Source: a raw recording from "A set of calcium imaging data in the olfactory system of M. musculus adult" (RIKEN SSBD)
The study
In vivo two-photon GCaMP imaging of the living adult mouse olfactory system (sensory neuron cell bodies, their axon terminals in olfactory bulb glomeruli, and mitral/tufted cell dendrites and cell bodies), comparing activity during nasal airflow and during odors.

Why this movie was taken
It is one of repeated trials on field anterior4 at airflow rates of 50, 100, 200 and 300 (probably mL/min), apparently to compare rates. This is rate 100, trial 3. The sample is mitral/tufted cell dendrites in olfactory bulb glomeruli; the GCaMP variant is not recorded. Both panels show the same 509 x 509 µm field, 1.99 µm per pixel. Left, gray: fluorescence, fixed contrast, lightly smoothed. Right: dF/F against the 0-9 s mean, 4 µm blur (black no change, red +30%, yellow +80%, white +150% or more, blue -25%, cyan -50%). 104 frames, 0.429 s apart, 3-frame running mean, 0.0-44.2 s of a 45 s recording. Stimulus times are not recorded; onset near 13 s is only inferred from sampled trials of the series, and the end is unknown. No motion or bleaching correction; detector offset not subtracted. Sniffs are not resolved; fast flicker or banding may be aliasing.

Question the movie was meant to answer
Does calcium signal in mitral/tufted dendrites change during nasal airflow without a stated odor, and if so where, when and in which direction?

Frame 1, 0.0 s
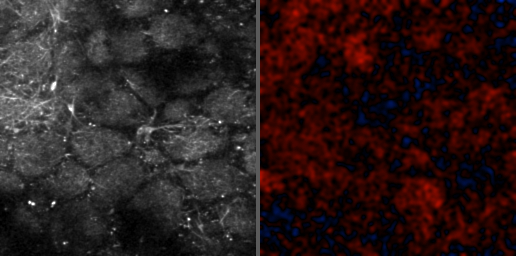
The mitral and tufted cells each send an apical dendrite into a glomerulus, where its tuft receives glutamate from olfactory sensory axons, typically all expressing the same odorant receptor. GCaMP in these dendrites outlines the glomeruli as rounded patches of fine neuropil, many about 100 µm across. The darker seams probably hold unlabelled juxtaglomerular cells and glia. A few bright bodies with branching processes sit between glomeruli and are probably tufted cells, and one sends its branches into the neighbouring glomerulus.

In other work, many sensory neurons respond to pressure as well as odor, so airflow alone can drive glomeruli. Periglomerular and short-axon cells can in turn inhibit the tufts, so dendritic calcium could rise or fall. This trial tests which happens at an intermediate flow rate.

The system is now in its baseline period, before the inferred onset. Calcium sits slightly above the 0-9 s mean across much of the field, most clearly in two separated glomeruli, one small and one larger. Those two may carry spontaneous or breathing-linked input. The diffuse excess could equally be early bleaching or focus drift, and one frame cannot separate these. No strong, glomerulus-wide activation or suppression is present yet.

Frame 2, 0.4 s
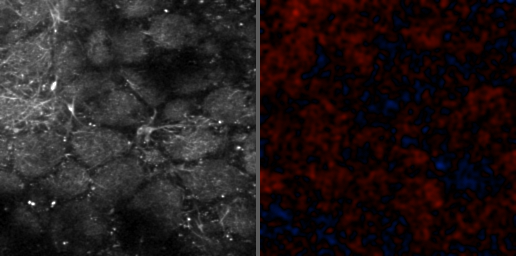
The mitral and tufted cells are still at rest, and the small calcium excess is settling toward the baseline mean. The two glomeruli that stood out at the start lose about half of their lead within 0.4 s, from roughly 9-13% above the mean to 5-6%, with the clearest remnant at one edge of the larger one. A brief spontaneous or breathing-linked input ending, with calcium then cleared from the tufts and GCaMP releasing it, would fit those two. The milder field-wide fall opens other trials of this field as well, so much of it is probably an effect of starting the scan rather than of the cells.

Calcium in the glomerulus beside the larger one now sits about 2% below its mean, where scattered low patches were already present. Lateral inhibition is possible, but the dip is small and close to the flicker, so it is not yet evidence of suppression. The dendrites and glomerular outlines hold their positions, so no large tissue movement explains the change.

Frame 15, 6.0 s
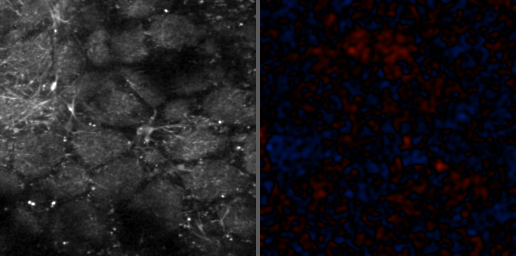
The mitral and tufted tufts are fluctuating at rest, with individual glomeruli rising and falling on their own schedules. The early field-wide excess is gone by 1.3 s. Calcium then sits slightly low across much of the field through about 4.3 s and returns toward the mean by 6.0 s. Bleaching alone would not recover, so slow focus drift or a shared change in breathing or network state is more likely.

The dip beside the larger glomerulus looks more real than I allowed: it deepens to about -7% and fills the glomerulus by 2.1 s, then fades, and calcium there is now slightly above the mean. A small glomerulus wedged among its neighbours dips just as far at 0.9-2.1 s and recovers. Two adjacent glomeruli, at least one of them low earlier, now rise together, while another has been a few percent low since about 3 s. Averaged over a glomerulus, these swings stay within about 8%. Spontaneous or breathing-linked sensory input, with local inhibition, is probable. A dip may only mean less drive, since the reference mean includes these swings. An airflow response must exceed them.

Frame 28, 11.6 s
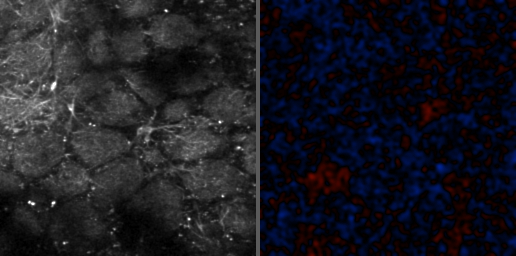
The mitral and tufted tufts pass through a staggered wave of excitation and then go quiet, still before the inferred onset. Calcium rises in several separated glomeruli by 6.9 s, spreads over much of the field by 7.7 s, persists mainly in one half at 8.6 s, then falls to slightly below the mean by 10.7-11.6 s. The glomerulus that had been low since about 3 s joins the rise and then drops again. Glomeruli peak at different times, favouring changing sensory or breathing-linked drive over a pure focus shift, though brain movement could contribute to the broad part.

One of the two glomeruli that rose together at 6.0 s is clearly below its mean at 9.9-10.7 s, so local inhibition or simply lost input could follow its activation. A glomerulus raised at 6.9 s rises again by 10.7-11.6 s, and the small wedged glomerulus, which dipped at 2.1 s, is also up by about 5%, while their surroundings stay low. All glomerular averages stay within about 10% of the mean, so these spontaneous swings set a low bar for any airflow response.

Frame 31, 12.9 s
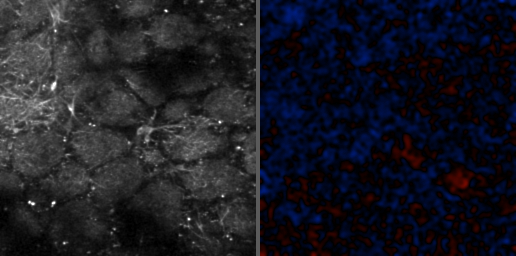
The mitral and tufted tufts are still trading small activations between glomeruli, and no coordinated airflow response has begun. Calcium in the two glomeruli raised at 11.6 s drains away: the larger is down to weak fragments by 12.4 s, and the small wedged one fades by 12.9 s. Beside the branching, probable tufted cell, a compact body roughly 10 µm across and the thin process curving from it brighten by about 10% at 12.0-12.9 s, with a weaker rise in the tiny glomerulus that the process skirts. The body lies against the branching cell but looks like a separate small juxtaglomerular cell, whose size fits that class (PMC6096045). A patch within a larger neighbouring glomerulus strengthens by 12.9 s.

Shifting spontaneous or breathing-linked input probably drives this turnover. The rises stay near 10% and begin before the inferred onset at about 13 s, so they are weak candidates for airflow responses. Calcium stays slightly low across much of the upper field, without a glomerular pattern, so a shared change in state, focus or bleaching explains it as well as inhibition.

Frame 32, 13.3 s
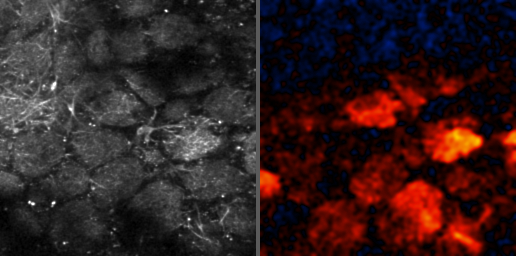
The mitral and tufted cells now receive a strong, coordinated drive that far exceeds the resting swings, consistent with airflow reaching the nose. Calcium rises together in separated glomeruli within one 0.4 s step. The strongest, averaging about 50% and higher in its core, is the glomerulus entered by the branching tufted cell's processes, while that cell's body hardly changes. Several others rise about 25-35%, and some neighbours only weakly. Individual dendritic branches also light up near the lower margin, so the signal follows tufts and processes, which a focus shift would not readily explain.

Sensory axons are probably releasing glutamate onto the tufts; in other work airflow alone activated about half of glomeruli at the axons and about 80% at mitral dendrites (reviewed in PMC13116878). Graded responses could reflect different receptor inputs, pressure sensitivity or local inhibition. The tiny glomerulus and the patch favoured at 12.9 s stay weak, so they did not foreshadow the main response.

The quiet upper field cannot yet be called unresponsive or inhibited: its straight lower border suggests those lines were scanned before onset, and averaging blunts the first amplitudes.

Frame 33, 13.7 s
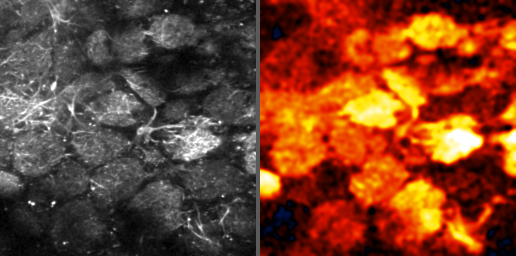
Airflow-timed excitation now recruits most mitral and tufted tufts in the field, still in a graded, glomerulus-specific pattern. The glomerulus entered by the branching cell's processes reaches about 150%, its central neighbour about 100%, and many others 40-80%. Sensory glutamate release is probably continuing, perhaps amplified by excitation among tufts sharing a glomerulus. Frame averaging stretches the rise, so its true speed is unresolved.

Upper-field glomeruli now rise strongly too, supporting scan timing, rather than inhibition, as the reason they looked quiet. A process linking the branching cell's region to the elongated glomerulus above it also brightens, while the cell body rises less; calcium probably enters mainly in the dendrites, though overlapping processes from another cell are possible.

Several glomeruli toward one side stay near 10-30%, and a lower one barely gains, so drive or local inhibition differs between them. Out-of-focus neuropil could add to the milder broad rise. No glomerulus is clearly suppressed.

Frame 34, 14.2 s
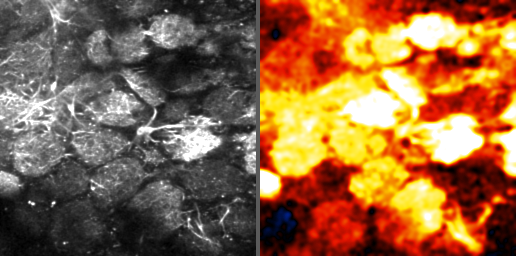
The mitral and tufted tufts are still being driven upward, but the recruitment is uneven. Calcium in the elongated glomerulus, its central neighbour and a rounded upper glomerulus joins the branching cell's target at or near 150%, where the scale no longer ranks them. The branching cell's body jumps from about 55% to 125% in this step, so it follows its target tuft by roughly 0.4 s. Large glomeruli on the opposite side climb from roughly 40-50% to 85-105%, so several that looked modest were still rising. Continued glutamate release, with recurrent excitation within each glomerulus, would fit; frame averaging also prolongs the climb.

The active territory ends sharply against an upper neighbour that reaches only about 30-40%, so most of the signal respects glomerular borders and is not simply spreading out-of-focus light. Lower glomeruli and the branches near the lower margin gain less now, perhaps approaching a plateau, having been scanned after onset one frame earlier. Two dim lower glomeruli stay near 15-30%, through weaker sensory input or stronger local inhibition. A third, in the far lower corner, is not recruited at all and sits a few percent below its mean; it is the only candidate for suppression so far.

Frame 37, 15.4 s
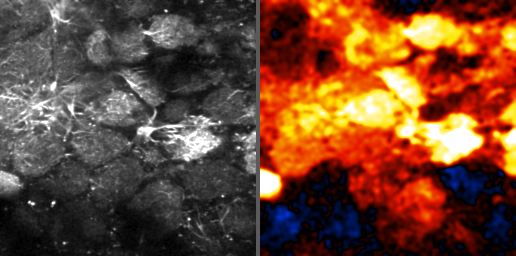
Excitation peaks and then recedes unevenly across the mitral and tufted tufts. Calcium in upper and middle glomeruli crests near 14.6 s, while the lower ones have already levelled off; those drop from roughly 75-100% to about 20-30% by 15.4 s. The branching cell's target and one at the field's side stay near or above 150%. Flow is probably still on, since a sibling trial at the highest rate keeps these glomeruli driven for several more seconds, so sensory adaptation or feedback inhibition fits this early decline better than the end of the stimulus.

The branching cell's body reached the scale limit by 14.6 s, after its target tuft, so somatic calcium joined late, perhaps through sustained spiking. By 15.4 s it is already falling.

The large, dim glomerulus below that target slips under baseline from 14.6 s and reaches about -5% while its neighbour stays active. The corner glomerulus, never recruited, deepens to about -10%, well beyond its resting range of about 4%. Lateral inhibition through periglomerular or short-axon cells is plausible, but reduced glutamate input would look the same, and often accompanied suppression of these cells in other work (PMC8059884). The tissue hardly shifts sideways here, which gives no support to movement as the cause.

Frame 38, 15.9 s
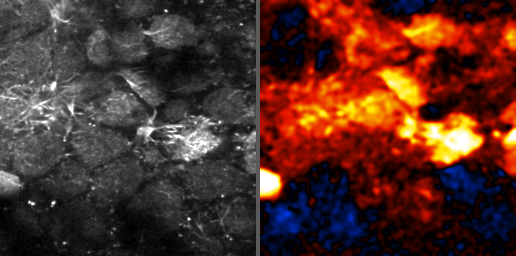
The mitral and tufted tufts are losing their drive across the field, each glomerulus on its own timetable. Calcium in the central neighbour drops from above 100% to about 65%, and in the elongated glomerulus to about 80%. Most lower glomeruli are nearly back to baseline. The branching cell's target averages about 125% with a core near 150%, while the small glomerulus at the opposite side stays near the scale limit. Those two may still receive input, or may simply be falling from a higher, clipped peak; GCaMP unbinding also slows the apparent decay. The branching cell's body, at about 90%, is now falling ahead of its tuft although it rose later, so its thick compartment does not hold calcium longest.

Suppression follows glomerular borders more clearly. The large dim glomerulus below the target holds its dip, part of the small wedged glomerulus slips just under baseline after a brief rise to about 35%, and the corner glomerulus sits at about -12%. Lateral inhibition or reduced sensory input fits, perhaps unmasked as out-of-focus excitation fades.

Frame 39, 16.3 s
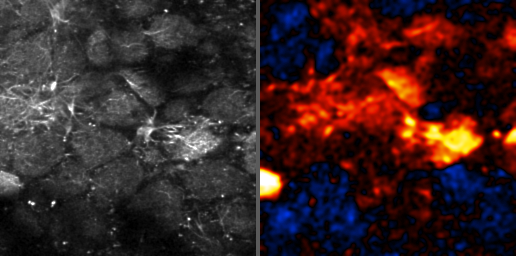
Excitation keeps draining from the mitral and tufted tufts, and more glomeruli now fall below their resting calcium. The central neighbour drops to about 30% and the elongated glomerulus to roughly 45-50%. The branching cell's target falls to about 80%, while the small glomerulus at the opposite side still averages about 135%, so its drive or its clipped peak outlasts the rest.

As diffuse neuropil signal fades, individual dendrites stay near 40-60%, and two compact bodies touching the branching cell emerge. The one above it still holds about 100% while the branching cell's own body is down to about 50%. They are probably separate small juxtaglomerular cells with their own slower decay, or cells that are still firing.

The upper dips now fill two adjacent glomeruli, split by a seam where a process stays at or above baseline. That border makes pure focus drift less likely and favours inhibition or lost resting input. The small wedged glomerulus also falls to about -5% beside active neighbours, as lateral inhibition would predict, though it dipped as far at rest. In the dim lower tissue the corner glomerulus holds at about -11%.

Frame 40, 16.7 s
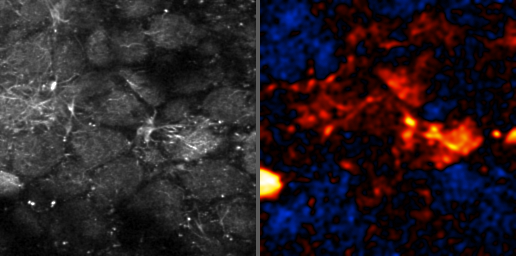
The mitral and tufted tufts are clearing their calcium faster than some thick dendrites and small cell bodies around them. Fine neuropil in the central neighbour falls from about 30% to near 10%, exposing a long, thin dendrite that crosses it and stays near 15-30%. The elongated glomerulus roughly halves, to about 20-25%, and the branching cell's target drops to about 40%, with bright branches above 50%.

The branching cell's own body clears at least as fast, reaching about 25%. The compact body above it, beside the process toward the elongated glomerulus, fades only from about 100% to 85% and now exceeds the tuft. It is probably a separate juxtaglomerular cell, about 13 µm across and slightly out of focus, that clears calcium slowly or keeps firing. The small glomerulus at the opposite side still averages about 120%.

The paired upper dips widen and nearly merge as the process between them dims to isolated spots. The wedged glomerulus reaches about -8% and the lower dips hold, so the spread of low calcium may reflect fading overlying excitation as much as new inhibition.

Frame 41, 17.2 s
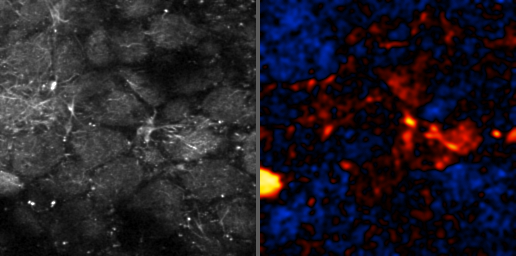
The mitral and tufted cells are nearing the end of this response, with calcium now held mainly in small cell bodies, thicker dendrites and one late-decaying glomerulus. The branching cell's target falls to about 20% and its own body to about 10%. The compact body just above that cell still holds about 65%, so the slow compartment is probably a neighbouring juxtaglomerular cell rather than the branching cell. A second compact body below it and one at the border of the glomerulus beneath the target stay near 25-35%. A thin dendrite in an upper glomerulus likewise stays slightly raised while the neuropil around it slips below baseline.

The small glomerulus at the opposite side is down to roughly 100%. Its long plateau was at least partly a clipped higher peak, though later or longer drive remains possible.

Low calcium now extends from the wedged glomerulus into the dim tissue beside it. The wedged dip deepens to about -11%, slightly beyond its resting swings, which is compatible with lateral inhibition there. The broader, shallow undershoot could reflect lost resting input, after-hyperpolarization or widespread inhibition.

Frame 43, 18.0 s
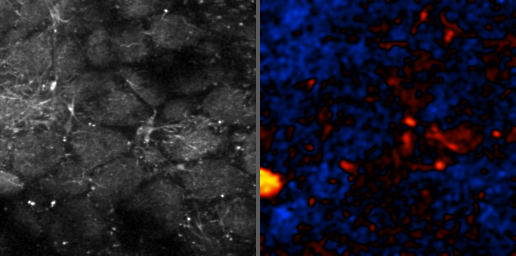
The mitral and tufted tufts have almost finished clearing the response, and most of the field settles slightly below its resting calcium. The elongated glomerulus is within about 5% of baseline and the branching cell's target within about 10%, with more along thicker branches. The central neighbour slips just under baseline. The branching cell's own body is back to baseline, while the compact body above it halves to about 30-35%, so that neighbouring cell is also clearing. The small glomerulus at the opposite side is still about 65%, far behind the rest.

Airflow probably continues, because a sibling trial at the highest rate still drives the same tufts at this time. If so, the output of most glomeruli at this rate has adapted almost completely within about 4 s.

The dip in the wedged glomerulus holds near -9% as its active neighbours fade, and the corner glomerulus stays at about -12%. Low calcium meanwhile spreads thinly across glomeruli that had been excited, so lost resting input or lasting inhibition could explain that broad part. Sibling trials at this rate show the same undershoot, which argues against bleaching or drift in this recording alone.

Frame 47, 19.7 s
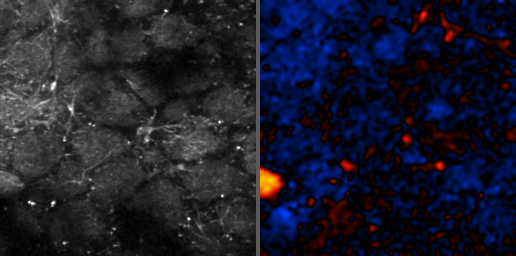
The mitral and tufted tufts are back near rest, with only a few cells and one glomerulus still holding calcium. The branching cell's target fades from about 8% to 2%, and its body is at baseline. The compact body above that cell is down to about 10%. The one below it holds 20-35% with a small rise near 18.9 s, and the one at the border of the next glomerulus stays at about 25-30%. These small cells look more like neurons still firing than like calcium draining away.

The small glomerulus at the opposite side stays near 60% from 18.4 s on. A clipped peak alone explains this plateau poorly, so prolonged sensory input or slower calcium removal is likely there; two sibling trials at this rate show a similar slow tail.

The thin dendrite in one upper glomerulus loses its excess, and that glomerulus becomes a rounded low patch by 19.3 s. The wedged glomerulus's dip reaches about -12% although its neighbours are nearly silent, so lost resting input or lasting inhibition is possible.

Calcium rises weakly in a dim lower glomerulus from 19.3 s, within the resting range. Thin processes near the upper border brighten slightly, though small tissue movement could do this. No second field-wide activation appears.

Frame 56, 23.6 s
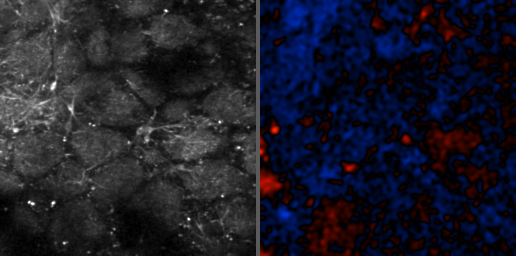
The branching cell's target glomerulus passes through a second, much smaller activation, while the rest of the field stays quiet. Calcium fills the tuft to about 10% at 20.6-21.4 s, drains by 22.3 s, then returns to about 6% by 23.2-23.6 s. Two of three other trials at this rate show similar weak late activity in this tuft, so continuing airflow probably drives some of it.

The branching cell's own body does not join: it stays about 4% below baseline. The cell that fires is the compact body below it, about 10 µm across, whose thin curving process brightens with it. Calcium there climbs from 22% at 19.7-20.2 s to a peak of about 50-65% at 21.9 s and falls to about 15% by 23.6 s, as in a fresh burst of spiking. It is probably a separate juxtaglomerular cell, so this is not a tuft-then-soma sequence within one neuron.

The compact body beside the glomerulus below the target, held near 25-30% since about 16 s, drops to baseline by 21.9 s, so its sustained input or firing stopped. The small glomerulus at the opposite side falls to about 17%. The wedged glomerulus's dip eases from about -12% to -7%, and the corner glomerulus stays near -10% until 23.2 s. The dim lower glomerulus remains slightly raised.

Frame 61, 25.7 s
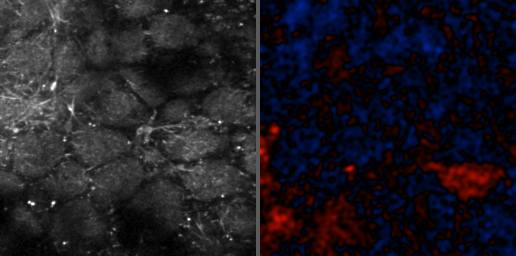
The mitral and tufted tufts change together again in a way that probably marks the end of airflow. Glomeruli that had kept some calcium lose it: the branching cell's target reaches baseline by 24.5 s, and the late-decaying small glomerulus drops to about 10%. At the same time the corner glomerulus, held near -10% since the main response, swings to about +12% by 25.7 s. All five other trials compared show the same upward turn there at 23.6-25 s, and at the highest rate the driven field falls just then, so flow probably stops near 23-24 s. Release from inhibition, recovered input or an OFF response would fit; OFF responses to odor occur in juxtaglomerular neurons in other work (PMC3578271).

The glomerulus directly below the target rises from 22.7 s and fills to its borders at about 12% by 25.3 s. The process entering it brightens together with the tuft, so a shared synaptic drive is probable; this rise varies between trials, so it may be spontaneous.

A bright body farther up peaks near 50-55% at 24.5 s, then declines, suggesting a fresh burst of firing. The dim lower glomerulus stays mildly raised, and upper dips shrink only partly.

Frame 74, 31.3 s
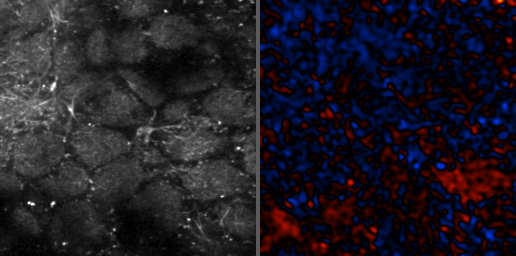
A few mitral/tufted tuft groups now sustain modest activity rather than trading brief pulses, while the earlier bright body toward the opposite side goes quiet by about 27.5 s. The glomerulus below the branching cell's target holds at about 10% throughout, with brighter parts near 20%. Six seconds is long for GCaMP decay after one burst, so repeated sensory or breathing-linked input, or persistent firing among its tufts, is probable.

The dim lower glomerulus strengthens to about 9% at 27.5-28.3 s, then fades to a partial patch by 31.3 s, while its corner neighbour stays near 10% throughout, lasting well beyond the probable end of airflow. Their different time courses argue against one shared drive.

From about 30.5 s, paired high and low fringes line the elongated glomerulus and branching cell's processes, as the brain shift of about 1 µm then present would produce. Fine flickers and any late fragmentation are therefore not secure calcium changes. No second coordinated response appears, and the upper low calcium persists in part.

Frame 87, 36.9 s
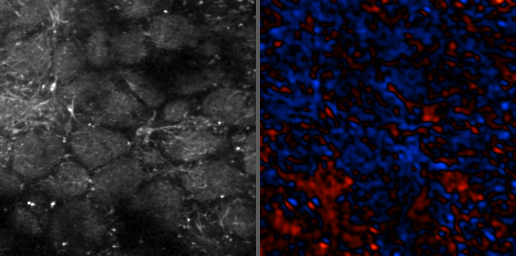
The mitral and tufted tufts keep turning over small, local activations, and one glomerulus that had been low now reverses direction. The small wedged glomerulus, below baseline after the main response, edges up from about -5% at 35.2 s to +4% by 36.9 s, with part of its tuft at 12-14%. It therefore remains excitable, so its earlier dip was probably inhibition or lost input.

A lower glomerulus, just above the dim one that stays raised, also fills to about 7% by 36.9 s. The same two glomeruli were raised together at 11.6 s, before the response, so this resembles spontaneous or breathing-linked activity at rest. The one below the branching cell's target is still well filled at 32.2 s; it then shrinks to a compact patch, perhaps a few tufts still active.

Paired fringes persist along the elongated glomerulus and a bright cell body, so the brain has probably settled slightly displaced, by about 1.5 µm. The broad low signal above is therefore weaker evidence for inhibition now than it was earlier, and no second coordinated response appears.

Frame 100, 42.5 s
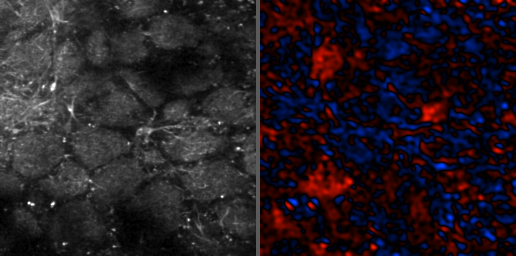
The wedged glomerulus's tufts now undergo a strong local activation, although this glomerulus sat below baseline after the main response. Its calcium fills from the partial patch of 36.9 s toward the borders by 38.6 s and peaks at 39.5-39.9 s, averaging about 33% with a core near 50%. It then falls to about 12% by 41.2 s and rebounds to about 17% by 42.0-42.5 s, so the drive comes in more than one pulse. The tuft also brightens in raw fluorescence, so small displacement cannot explain it, and the glomerulus just above it brightens weakly at 39.0-39.9 s while other neighbours stay quiet. A burst of sensory input, perhaps breathing-linked, or release from local inhibition is probable. It far exceeds the roughly 10% resting range, so size alone does not mark an airflow response; field-wide synchrony does.

A small upper glomerulus rises from 37.8 s to about 15%, while the lower glomerulus waxes and wanes between about 5% and 13%. The dim one beneath that and the patch below the branching cell's target fade.

Much of the upper low signal recovers, so irreversible bleaching was not its main cause.

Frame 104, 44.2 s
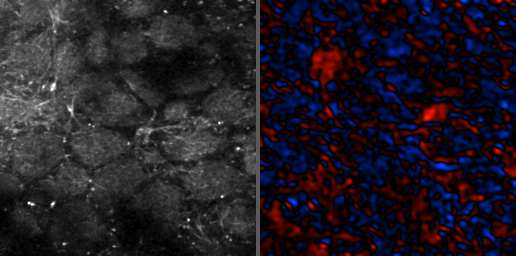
The mitral and tufted tufts end the recording with independent local activity. Calcium in the lower glomerulus holds near 13% through 43.3 s, then drains to weak fragments of about 5% by 44.2 s, as expected when input stops and calcium is cleared. The wedged glomerulus weakens to about 9% by 43.3 s, then recovers to about 16% with a compact core near 30%, so a fresh, small burst of sensory input is probable. The small upper glomerulus stays near 13%. These opposite courses argue against shared drive or focus shift, although paired fringes show that the slight displacement persists.

Across this trial, dendritic calcium changes mainly upward: one synchronous, graded activation begins near 13.3 s, peaks around 14.6 s and largely clears by 18 s, although airflow probably lasts until 23-24 s. The corner glomerulus instead falls below baseline during that window and reverses at its end, in this and sibling trials, so a smaller downward response is also likely. Whether it comes from lateral inhibition or reduced input is unresolved. Later activity is local and staggered, so its link to airflow is unproven.

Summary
Mitral and tufted cells send dendritic tufts into glomeruli, where olfactory sensory axons excite them with glutamate and local interneurons can inhibit them. GCaMP here reports calcium in those tufts. From 1.3 to 12.9 s, individual glomeruli rose and fell on staggered schedules, within about 10%. From 13.3 s, many glomeruli rose together but to different heights. Several, including the branching cell's target, reached or passed 150% near 14.2-14.6 s, while some neighbours stayed near 10-35%. Sensory glutamate release probably drove this, with receptor type and local inhibition probably setting each amplitude. Most of the field was near or slightly below baseline by 18 s; a few small cell bodies and one small side glomerulus cleared later. The dim corner glomerulus was never excited: it fell to about -10 to -13% and turned upward only at 23.6-25.7 s. In a sibling trial at rate 300 the driven field fell at 23-24 s, so airflow probably lasted about 10 s and this trial's excitation adapted well before it ended. Afterwards single glomeruli activated locally, including the wedged one at about 33% at 39.5-39.9 s. No second coordinated excitation followed.

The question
Largely yes. Dendritic calcium changes mainly upward, in a glomerulus-specific pattern across much of the field. The 13.3 s frame shows the start, 14.2-14.6 s the peak, and 16.3 s both the lingering activity and the dips; the resting frames through 12.9 s give the comparison. All five other trials compared (three at rate 100, one each at 50 and 300) start at about 13 s as well, so the response is time-locked. Suppression is smaller. The corner glomerulus is the best case, exceeding its resting range of about 4% and reversing near the probable end of flow, an upward turn seen in every trial compared. The wedged glomerulus's dip, about -12%, barely exceeds its resting dip of -7%. The broad upper lows recur at this rate, so drift in one recording is unlikely, but lost resting input and inhibition look alike: in other work, suppressed calcium in these cells was nearly always accompanied by suppressed glutamate input (PMC8059884). The link to airflow rests on inferred timing, with no sniff record or no-flow control, and contaminating odor is not excluded. Single trials at 50 and 300 do not settle rate dependence.

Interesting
The corner glomerulus fell while its neighbours were excited and rose as airflow probably stopped, ending about 12% above baseline. It may be inhibited, or lose sensory input, during flow and then rebound. I am confident of the reversal and moderately confident that it marks the end of flow. Recorded stimulus times with varied durations, imaging of its sensory axons, and local GABA receptor block would test this.

The branching cell's body rose about 0.4 s after its target tuft, and the order repeated in all five other trials compared, far more than the scan offset between them. Synaptic calcium may enter the tuft before spiking loads the soma, or the thick soma may simply fill more slowly. It did not clear more slowly. That this cell feeds that tuft is less certain, since a process also runs toward the elongated glomerulus. Sparse labelling with fast imaging and electrical recording would test it.

Compact bodies about 10-13 µm across next to the branching cell kept their own timing. One faded slowly after the response, and another fired alone at 21.0-22.7 s. They are probably other juxtaglomerular cells; their type needs a marker or a reconstructed arbor.

The small side glomerulus stayed near 60% at 18.4-19.7 s, and lost its calcium late in other trials at this rate too. Prolonged input or slow clearance is possible, with its peak clipped. Unclipped traces and sensory-axon imaging would help.

